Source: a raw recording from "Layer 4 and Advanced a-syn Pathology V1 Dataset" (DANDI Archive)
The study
Alpha-synuclein preformed fibrils, which seed Lewy-like aggregates, were injected into mouse primary visual cortex (V1), and neuronal calcium was later imaged there in vivo to follow layer 4 activity (3-6 months after injection) and, in another mouse line, advanced pathology.

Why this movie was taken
It is one of many runs in the collection, not chosen for its content. It shows live Scnn1a-Cre:GCaMP8s mouse 1004 at 3 months; the file does not say whether this mouse received fibrils or was a control. The run is labelled DG, read as drifting gratings; stimulus times are not stored. Two-photon imaging shows GCaMP8s, mainly in layer 4 excitatory neurons; it brightens when they fire and does not label aggregates. Left: fluorescence, fixed contrast. Right: same field, dF/F above each pixel's 30th percentile in this clip, black 0% to white +64%; fine speckle is noise and embossed edges are tissue motion. The clip is raw frames 523-1122 of 1500 (10 Hz), 4 averaged per frame: 150 frames, 0.4 s apart, 0 to 59.6 s. Frames were rigidly aligned, smoothed and shrunk from 512 to 320 px; brief events are blurred. Bleaching is uncorrected. Spatial scale is unknown; the view may be rotated or mirrored.

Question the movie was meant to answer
Which cells, if any, change in fluorescence during the run, when, and are changes isolated or shared across the field?

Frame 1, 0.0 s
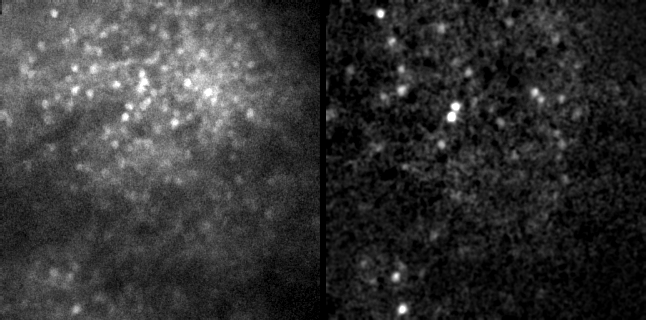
Layer 4 excitatory neurons of mouse V1 receive visual input from the thalamus and pass it to other cortical layers. When one of these Scnn1a-Cre neurons fires, calcium enters through voltage-gated channels and binds GCaMP8s, so its soma brightens and then fades as calcium is pumped out. In mouse V1 generally, neighbouring cells often prefer different orientations, so a drifting grating tends to recruit a scattered subset. The run can show which cells fire and whether they fire together. It cannot show aggregates, and this mouse's fibril status is unknown.

The clip opens mid-run with the network already active, but sparsely. Two adjacent somata in the labelled cluster are far above their own baselines, as are a few distant cells near the field's edges, while another pair and several single cells are moderately raised. Most other labelled somata stay near baseline, including some of the brightest in raw fluorescence, which probably reflects high resting calcium or indicator expression rather than firing now. The diffuse glow around the cluster, probably neuropil and out-of-focus cells, shows no comparable rise, so activity is cell-specific rather than field-wide. Whether a grating or spontaneous input drives it cannot be told, and the two neighbours may simply share input.

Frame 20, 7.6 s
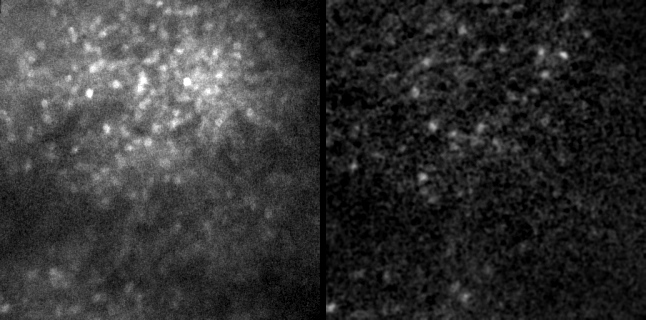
The active set of layer 4 neurons turns over: the cells firing at the start fall silent and a different scattered group takes over. The two adjacent somata decline in parallel, at about half strength by 2.8 s and close to baseline by 4.0 s, while one edge cell drops to about a third of its signal by 0.8 s. GCaMP8s halves in roughly 0.2 s in fly visual neurons (PMC10060165), so the pair probably kept spiking at a falling rate. Their parallel decline fits shared input but does not prove it.

Other single cells brighten for 1-2 s between 0.8 and 3.2 s, one of them at the field edge. From 4.8 s two cells on the far side of the cluster rise, joined by 6.4 s by several others nearer its centre; many remain weakly raised at 7.6 s. This could be a new grating direction or spontaneous drive.

The whole field also sinks to a low at 4.4 s, just when the fewest somata are active, and rises again by 6.4 s as the new group appears. Diffuse signal that follows somatic activity this way is probably mostly neuropil, meaning the calcium in dendrites and axons, although a change in excitation could add to it.

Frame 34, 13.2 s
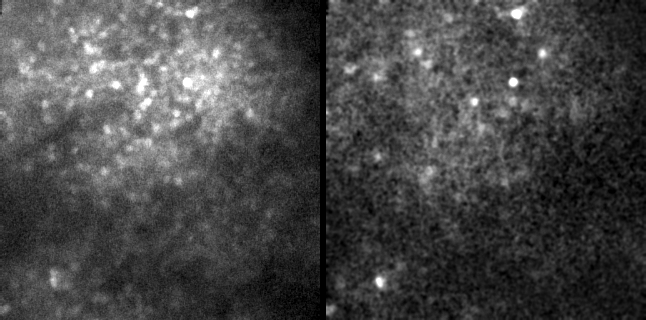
The active layer 4 ensemble turns over again, and one neuron now fires persistently. The weakly raised cells of 7.6 s mostly fade by 8.4 s. At 8.8 s the soma that is brightest at rest in the whole field switches on within 0.4 s, to more than 50% above its baseline. It stays strongly raised through the field-wide dip at 9.6-10.0 s, then strengthens and holds through 13.2 s. GCaMP8s normally decays faster than this, so the cell is probably still spiking, and a bright resting cell can clearly still respond. A nearby soma, weakly active earlier, also stays raised, while the cell just beside the persistent one is active from about 10.8 to 12.8 s, then weakens.

Two cells at the field's border flare at 11.2 s. From 12.8 s widely separated cells rise strongly, including one near the field edge and one far outside the cluster. Near-simultaneous recruitment suggests shared drive, perhaps a grating or an arousal change. Haze also returns, strongest around the cluster, which fits neuropil activity.

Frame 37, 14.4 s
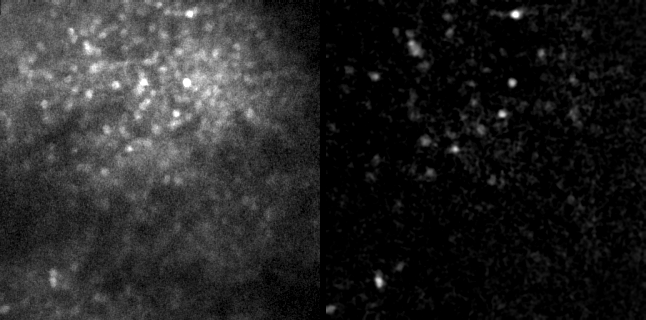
The active layer 4 ensemble keeps turning over within about a second, now by staggered handoff between individual cells. One mid-cluster soma that was strong at 13.2 s loses about half its excess over the surroundings by 14.4 s, and one nearer the margin declines gradually. As they fade, a neuron close to the persistent one, barely visible at 13.2 s, climbs to a peak at 14.0 s. Another, deeper in the cluster, follows about 0.4 s later and is still rising at 14.4 s. This staggered timing argues against one synchronous burst and fits cells with different tuning or response latencies. The edge cell is at its strongest at 14.4 s and the distant cell is still well raised, so both are probably spiking, while the persistent neuron has started to decline.

The diffuse signal drops in two steps and reaches baseline nearly everywhere at 14.4 s. Similar dips came near 4.4 and 9.6-10.0 s. The haze changes in proportion to how brightly each patch of tissue is labelled, whereas stray light from a screen would add about the same amount everywhere. It therefore more probably reflects neuropil activity, with excitation changes possible, and without stimulus times the dips cannot be tied to grating cycles.

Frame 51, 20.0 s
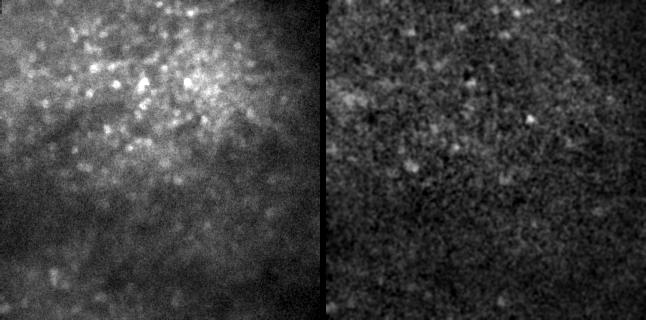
Layer 4 activity passes to another sparse set of neurons as the long-active cells wind down. The persistent neuron and its recently recruited neighbour weaken by 15.2 s and are near baseline by 16.4 s, so their drive has probably ended. The distant cell outside the cluster also declines over about 2 s, while the edge cell stays weakly raised. A soma deeper in the cluster weakens to 15.2 s, then flares again, peaks at 16.0 s and remains the clearest active cell at 17.2 s against a field-wide dip. This looks like a second burst of spikes after a brief pause.

From 17.6 s a neuron on the far side of the cluster rises and holds a plateau from 18.4 s to 20.0 s, so its drive is sustained. Another on the near side stays modestly raised. Their separation fits tuned or spontaneous recruitment of scattered cells.

The shared signal dips again at 16.4-17.2 s, only 2-3 s after the 14.4 s low, so the dips are not evenly spaced as simple stimulus cycles would be. The dip includes cell-poor tissue, yet it coincides with few active somata and lifts at 18.0 s as new cells join, which favours neuropil activity shared across the field.

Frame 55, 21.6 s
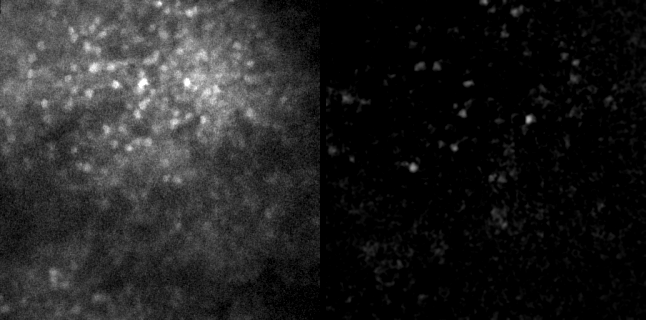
Two widely separated layer 4 neurons keep firing while a few others join briefly, so the active set overlaps from moment to moment rather than turning over all at once. The neuron on the far side of the cluster stays about 35-40% above its surroundings from 20.4 to 21.6 s, which fits uninterrupted spiking. The near-side neuron strengthens to 20.8-21.2 s and remains raised, which suggests renewed spiking.

At 20.4 s a bright-resting soma in the cluster and a cell near the field edge switch on, and a small central group rises. The edge cell is largely gone by 21.2 s; the bright-resting soma peaks at 20.8 s and fades by 21.6 s.

The diffuse signal falls from 20.8 s, first in cell-poor tissue and then across the cluster, nearly vanishing by 21.6 s. A slight tissue shift accompanies the start of this drop, but by 21.6 s the somata match their usual pattern while the haze stays low. Waning neuropil activity is therefore the likelier main cause. Somata that stand out against the low haze are the most secure evidence of firing.

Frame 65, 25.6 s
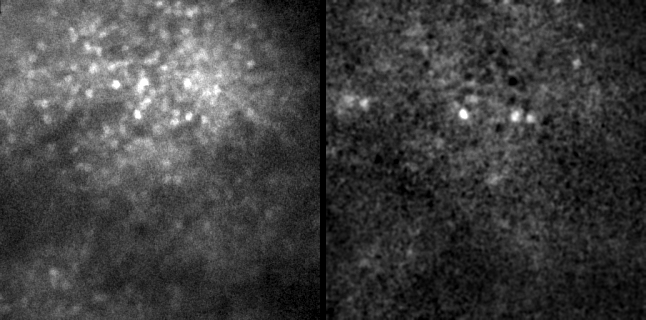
Layer 4 activity narrows to a few neurons, and these then intensify together. The far-side neuron keeps firing but weakens to 24.8 s, while the near-side neuron fades into the background by about 23.6 s, so its drive has probably ended. A soma in the middle of the cluster, weakly raised since 20.4 s, stays detectable through the deep field-wide dip at 24.8 s. By 24.4 s a cell just beside the far-side neuron has joined. All three are bright by 25.6 s, the central soma most strongly, and so is a small group near the field edge. This fits a shared burst of input, visual or internal, reaching already active cells.

Diffuse fluorescence also jumps by about a fifth at 25.6 s, but some somata stay dark against it, including the brightest resting cell. A simple rise in excitation would lift them too, so added neuropil activity is likelier. The timing fits: the tissue around the cells brightens in the same 0.4 s as the cells themselves. The compact somatic responses far exceed the haze.

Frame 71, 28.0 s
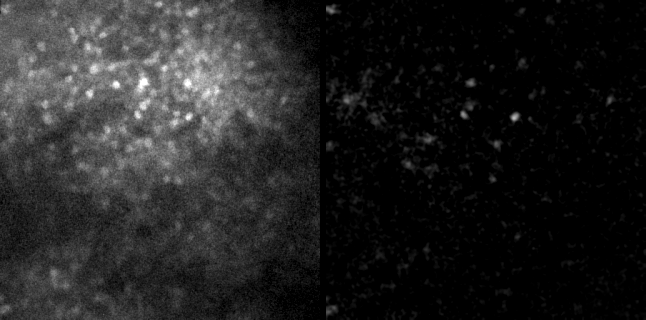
The shared burst in layer 4 widens, then breaks up cell by cell. By 26.0 s, as the central soma and the two far-side neighbours stay active, several more cells have joined: one well outside the cluster, one at the field edge, and dimmer somata in the cell-sparser part of the cluster, two of which strengthen further by 26.8 s. Recruitment of widely separated cells within about 0.4 s supports common input, though a grating cannot be separated from internal drive.

The neurons then leave at different times, and the lead on the far side changes hands. The neuron that had been firing there since 17.6 s dips at 26.4 s, recovers briefly and is nearly gone by 28.0 s. Its newly recruited neighbour becomes the stronger of the two from 26.0 s and is the clearest cell at 28.0 s. The central soma falls mainly from 27.6 s. Such staggering probably reflects different spike durations rather than one common shutoff.

Diffuse signal dips at 26.4 s without dimming the two strongest somata much, returns, then collapses field-wide at 28.0 s as active cells drop out. Fading neuropil activity probably contributes to that collapse.

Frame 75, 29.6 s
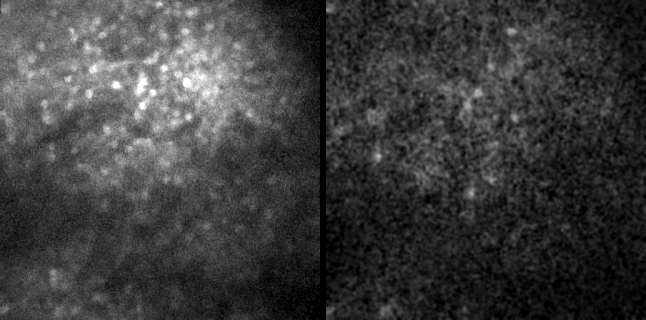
Layer 4 hands activity from the last cells of the burst to a new scattered group. The far-side neuron that joined at the start of the burst remains clear through the deep field-wide dip at 28.4 s, so it was probably still spiking. It weakens to 28.8 s and then stays modestly above its surroundings, so its drive has probably waned without ending. The mid-cluster soma of the burst stays weakly raised to 29.2 s and is nearly lost in the haze by 29.6 s.

Close beside that soma, two neighbours rise together at 29.2 s and outlast it. By 29.6 s, separate cells at opposite margins of the cluster have also brightened. Local succession plus distant recruitment fits differently tuned cells receiving new input, visual or internal.

The diffuse signal climbs at 29.2 and again at 29.6 s, more around the cluster than in cell-poor tissue, while the somata keep their usual sharpness and pattern. Neuropil firing is the likeliest main source, with a share from excitation possible, so the compact somatic rises remain the secure evidence for individual cells.

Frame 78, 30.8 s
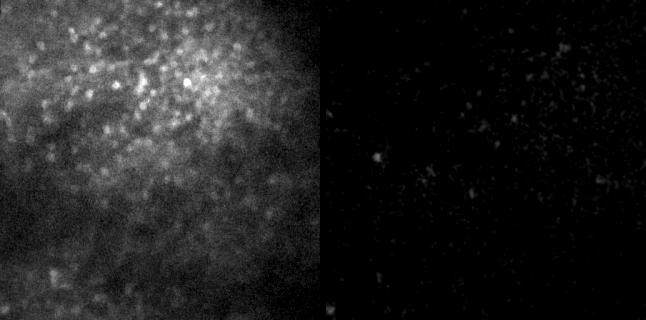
Layer 4 activity narrows to one clearly sustained neuron as the newly recruited group drops out. A cell at the cluster margin, already rising at 29.6 s, strengthens to a peak at 30.0 s and stays well above baseline through the field-wide dip at 30.8 s, so it probably kept spiking. A cell at the field edge, far from the cluster, also stands out by 30.8 s, so the surviving activity remains spatially scattered.

The two adjacent mid-cluster neurons weaken at 30.0 s and are barely detectable from 30.4 s, most likely because their drive was brief. Another cluster neuron, beside the brightest resting soma, peaks at 30.0 s, dims by 30.4 s and is nearly lost by 30.8 s, which fits a short burst of spikes.

The diffuse signal falls first in cell-poor tissue, then nearly everywhere, with faint residue in one part of the cluster. The somata stay in register and as sharp as usual meanwhile, so a focal shift is unlikely; neuropil activity waning along with the somata explains it better.

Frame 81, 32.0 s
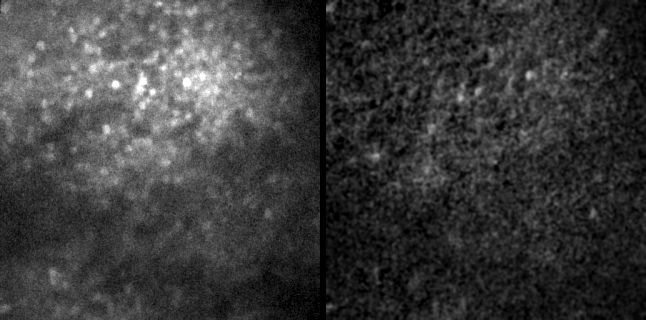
Layer 4 passes through its quietest moment so far, then a few scattered neurons begin to brighten. At 31.2 s nearly every soma is at baseline and the diffuse signal is about 16% below its usual level, so somata and neuropil fall silent together. The sustained margin neuron has dropped to a trace, so its spiking has probably waned, and only a faint patch on the opposite side of the field remains.

From 31.6 s a neuron beside the brightest resting soma rises, the same one that fired briefly at 30.0 s, and it strengthens by 32.0 s. By then two neighbouring mid-cluster somata, one on the near side of the cluster and a cell in sparser tissue also stand out. The margin neuron reappears weakly. This fits new input to a scattered subset, visual or internal.

At 32.0 s many small somata show paired light and dark edges. That is a sideways jolt of less than a pixel, perhaps from animal movement, and it could create or distort some weak responses. It is not a loss of focus and would not lift the whole field, so the returning haze probably includes neuropil activity.

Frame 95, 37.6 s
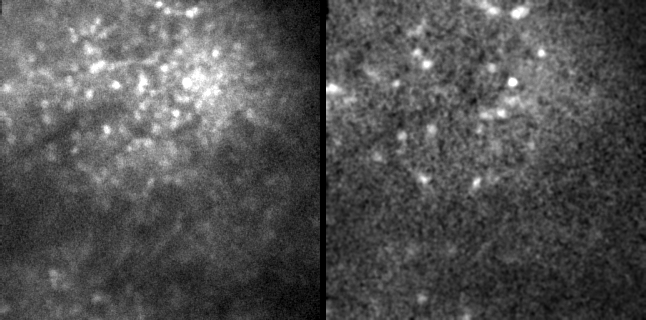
Layer 4 shifts from sparse, staggered firing to its broadest recruitment since the quiet moment. From 32.4 s two cells on one side of the cluster switch on and stay raised while the field dips at 32.8 s. A mid-cluster neuron and one far outside the cluster become strong by 33.6-34.0 s. The mid-cluster cell peaks at 34.4-34.8 s and halves by 35.2 s, whereas the distant one holds to about 36.0 s. A bright-resting soma in the cluster is the other clearest cell at 35.6 s.

From 36.4 to 36.8 s many separated neurons light up almost together, including two neighbours, and the brightest resting soma jumps to a strong response. The mid-cluster neuron revives weakly. This suggests shared excitatory drive, visual or internal. Composition then changes by 37.6 s: one strong cell falls by about half and another weakens, while cells at the cluster margins join and the brightest resting soma persists, so tuning or response latency probably differs between cells.

Haze jumps at 37.6 s as more cells join, most around the cluster, which fits neuropil firing driven by the same input.

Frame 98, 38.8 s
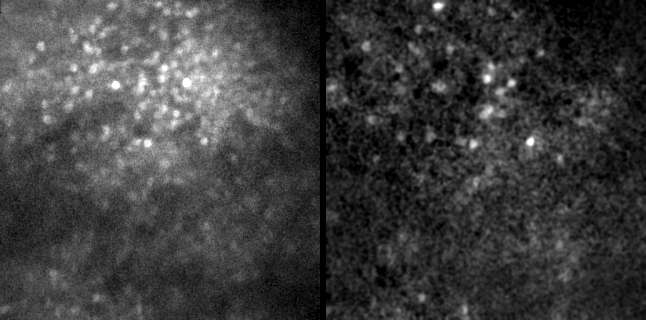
Layer 4 activity reaches its widest point and shifts from the cluster margins toward a compact central group, probably new input to differently tuned cells. By 38.0 s a neuron near the cluster's boundary, at baseline at 37.6 s, switches on abruptly, and two mid-cluster neighbours are active together. One of them is gone by 38.8 s while the other stays strong, so their spiking diverges despite any shared drive.

A soma near the brightest resting cell builds from 38.0 to 38.8 s, and another central neuron joins at 38.4 s. Both, and the boundary neuron, stay clear through the diffuse drop at 38.8 s, so they probably kept spiking. The brightest resting soma declines with the haze but remains well above its surroundings, and several margin and edge cells fade.

Diffuse signal peaks at 38.0 s, about a fifth above its usual level, when the number of active somata is also at its highest, which supports shared neuropil activity. The resting pattern of somata matches its usual form less well at 38.4-38.8 s, so a small focal shift probably adds to the apparent turnover.

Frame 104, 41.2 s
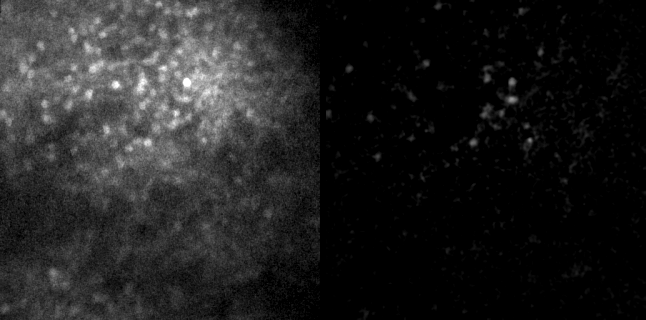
Layer 4 firing moves from the central group to distant cells, then returns beside the brightest resting soma. The boundary neuron stays strong through 39.6 s, so it probably kept spiking, while most central neighbours weaken unevenly. Between 39.2 and 39.6 s three widely separated cells at the field's margins switch on, most strongly one neuron that also brightens clearly in raw fluorescence. Their near-simultaneous onset suggests shared input, visual or internal. One has halved by 40.4 s and a second is falling, whereas the strongest holds its full signal until then and is a trace by 41.2 s.

At 40.4 s a neuron just beside the brightest resting soma switches on. That soma has stayed raised throughout, at a lower level than at its peak, so it is still firing rather than restarting. Both outlast the boundary neuron, which is down to a trace by 41.2 s. The boundary neuron looks distorted, so a small tissue shift could contribute to this local handoff.

Diffuse signal collapses at 40.8 s in cell-poor tissue, then across the cluster by 41.2 s, as many of the active cells also drop out. The somata stay in register, so waning neuropil activity, perhaps with some excitation change, fits better than defocus.

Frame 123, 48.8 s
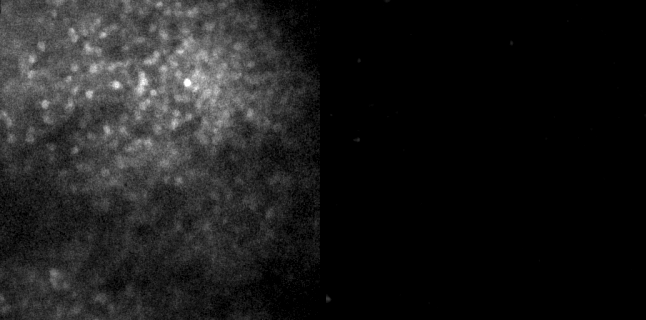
Layer 4 firing moves from the central cluster to two neurons near the field edge, returns briefly to the centre, then almost ceases. The brightest resting soma outlasts its neighbour at 42.4 s but is weak by 44.4 s. Meanwhile a neuron at the very edge switches on at 41.6 s and is strong from 42.0 to 44.0 s. A nearby cell, only weakly raised at first, peaks at 44.0 s. Both also brighten in raw fluorescence and then decline, becoming weak by 46.4 s. Their staggered rise fits partly shared input, visual or internal, though tissue motion could affect the cell cut by the border.

Diffuse signal jumps at 44.8 s, strongest around the cluster. The brightest resting soma fires again in the same frame, and by 45.2-45.6 s a compact group of central neurons has joined it, including one just beside it. This suggests a short local burst with shared input. At 46.4 s the remaining haze lies mainly over cell-poor tissue, while a cell far outside the cluster and one at its margin stand out modestly.

At 48.8 s almost every cell is at or below baseline and the diffuse signal is at its lowest, about a fifth below its usual level. The resting somata stay sharp and their contrast drops only about half as much, so this is probably real quiet in both somata and neuropil, with a smaller share from excitation. Weak firing could still be hidden.

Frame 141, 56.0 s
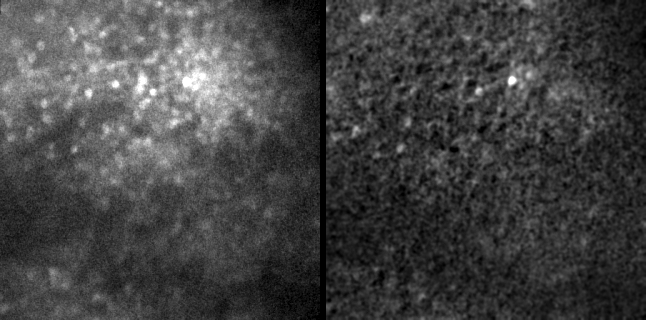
Layer 4 emerges from the quiet moment with sparse firing, then the brightest resting soma becomes its dominant active cell. Diffuse signal returns by 50.0 s with few distinct somata, which suggests weak, distributed neuropil activity or an excitation change. By 50.0-51.2 s several separated cells toward one side of the cluster are modestly raised, but most soon weaken. A cell far outside the cluster is clear at 52.4 s and fading at 53.6 s.

The brightest resting soma is already raised at 50.0-50.8 s. It peaks modestly at 52.4 s, falls to a low level at 53.2-53.6 s, then jumps within 0.8 s to more than 50% above baseline at 54.4 s and stays near that level through 56.0 s. Its fall exceeds the surrounding dip, so it probably nearly paused and then fired a longer, stronger burst. Two margin neurons join at 54.4 s and fade by 56.0 s, suggesting shared input, visual or internal.

At 56.0 s two neurons flanking the dominant soma also stand out, but the light-dark edges on many somata show a sideways tissue jolt, making this latest recruitment less secure.

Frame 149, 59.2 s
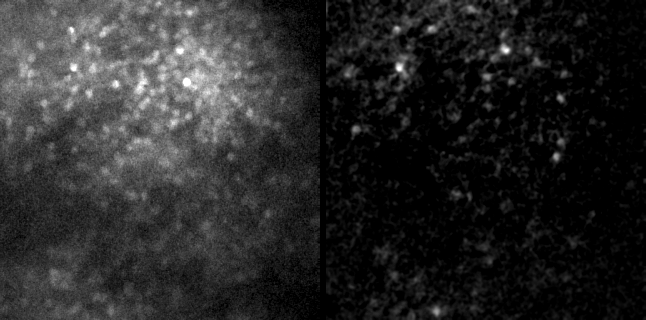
Layer 4 activity passes from the dominant soma to its neighbour, then to scattered cells on both sides of the cluster. The brightest resting soma is still strong at 56.4 s and wanes gradually, approaching baseline only by 58.8 s, so its long burst probably tapers rather than stopping at once. One of the two neurons flanking it at 56.0 s is gone by 56.8 s and the other is back in the haze, so tissue motion probably produced part of that recruitment.

By 57.2 s an adjacent neuron, a cell on the far side and one at the distant field edge have switched on. The far-side cell halves within 0.4 s, whereas the edge cell strengthens to 58.0 s and persists to 59.2 s, suggesting longer spiking. Another far-side neuron and a nearby pair join by 58.0 s. One neuron on the opposite side builds up from 57.2 s to 59.2 s, and another in the cluster is strong by 58.8 s. Staggered onsets fit differing tuning or latency, visual or internal.

Diffuse signal collapses at 59.2 s. Somata stay distinct, but their resting pattern matches its usual form less well from about 58 s, so a small focal shift may join waning neuropil activity here. The two strongest neurons remain bright through it, which makes their firing secure.

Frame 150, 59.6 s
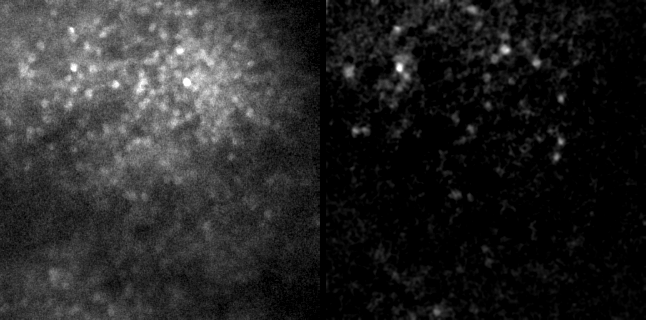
Layer 4 ends the clip as it began, with a few scattered neurons firing against a quiet background. The neuron that built up from 57.2 s holds its peak, and the other strong cluster neuron dims only slightly, although diffuse signal sinks further, mainly in cell-poor tissue. Both are probably still spiking.

Membership still shifts around them. A cell near the field edge on the first neuron's side strengthens, as does one at the opposite margin of the cluster, and a weakly active soma gains a neighbour of similar brightness. Meanwhile, one cell near the field border drops out and the distant edge cell fades. A single 0.4 s step cannot separate brief spiking from a small focal shift in the weaker cells.

Across the minute, the secure changes are cell-specific and staggered, with occasional near-simultaneous recruitment that suggests shared input. The field-wide haze tends to be high when many somata are active and low when few are, so it is probably largely neuropil, with excitation and small tissue shifts adding to it. Without stimulus times neither pattern can be tied to gratings.

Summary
Layer 4 excitatory neurons receive thalamic input to V1 and relay it to other layers; spiking admits calcium, which brightens GCaMP8s. Over this minute, activity passed among small, scattered and partly overlapping groups of cells. At 0.0 s two adjacent somata and several distant cells were active; the pair faded by about 4 s. The soma that is brightest at rest switched on at 8.8 s and stayed raised to about 16 s, probably through continued spiking. A shared burst at 25.6-26.8 s broke up cell by cell, with a newly recruited neuron outlasting the neighbour that had fired since 17.6 s. Near-silence at 31.2 s gave way to broad recruitment at 36.4-38.8 s, the widest of the clip, and separated marginal cells switched on almost together at 39.2-39.6 s. After a short central burst at 44.8-45.6 s the network fell quiet at 48.8 s. The brightest resting soma then fired again, modestly at 52.4 s and strongly from 54.4 s, tapering by 58.8 s. Two strong neurons and several weaker ones were active at 59.6 s. Diffuse signal swung by about a fifth around its usual level, tending to rise with the number of active somata, so it is probably largely neuropil.

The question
The movie answers most of this. Individual somata clearly change: the adjacent pair at 0.0 s, the brightest resting soma from 8.8 s, the margin neuron persisting through the dip at 30.8 s, and the two strong cluster neurons at 59.6 s stand out from their surroundings. Most secure changes are cell-specific and staggered, with some near-simultaneous recruitment at 25.6-26.0, 36.4-36.8 and 39.2-39.6 s suggesting common input. Diffuse changes are shared across the field. They track the count of active somata (correlation about 0.7) and scale with local labelling, which argues against uniform stray light. Soma contrast follows them only about half as strongly, which argues against excitation alone. Small tissue shifts make weak events at 32.0, 38.4-38.8 and after 56.0 s less secure. Without stimulus times or fibril status, nothing can be tied to gratings or pathology.

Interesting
1. Some neurons stay raised for seconds, such as the brightest resting soma from 8.8 to about 16 s. GCaMP8s halves in roughly 0.2 s in fly visual neurons (PMC10060165), so this probably means sustained spiking, from prolonged input or altered excitability. About 30% of the clear events here last 3 s or more, against 12-20% in three other runs, one of them from this mouse, so the excess belongs to the run and not clearly to the animal. Moderately sure. Test with full-rate spike inference, stimulus and running records, and targeted electrophysiology.

2. Neuropil and somata fall silent together, most clearly at 31.2 and 48.8 s, and the link between haze and active somata recurs in three other runs. In layer 2/3 of mouse V1, neuropil signals are coherent over at least 200 micrometres and depend on brain state (PMC5519560), so the lulls may reflect arousal or gaps between stimuli. Moderately sure of the link, unsure of its cause. Test by recording pupil, running and stimulus times, and by comparing soma-targeted GCaMP.

3. Neighbouring somata sometimes fire together (0.0-3.2 s) and sometimes diverge (38.0-38.8 s, 25.6-28.0 s). Local cells may share some thalamic or recurrent input yet differ in tuning. Low confidence: examples are few, and neuropil or motion could link neighbours. Test pairwise correlations against distance after neuropil subtraction, using repeated gratings and spontaneous periods.

4. Bright resting somata behave differently: the brightest fired in repeated bouts, while others stayed near baseline at 0.0 s. Resting brightness may reflect indicator expression, high calcium or tonic firing, and so would not alone mark an unhealthy cell. Fairly sure of the difference, unsure of its cause. Test with a co-expressed reference fluorophore, calcium lifetime imaging and repeat sessions.

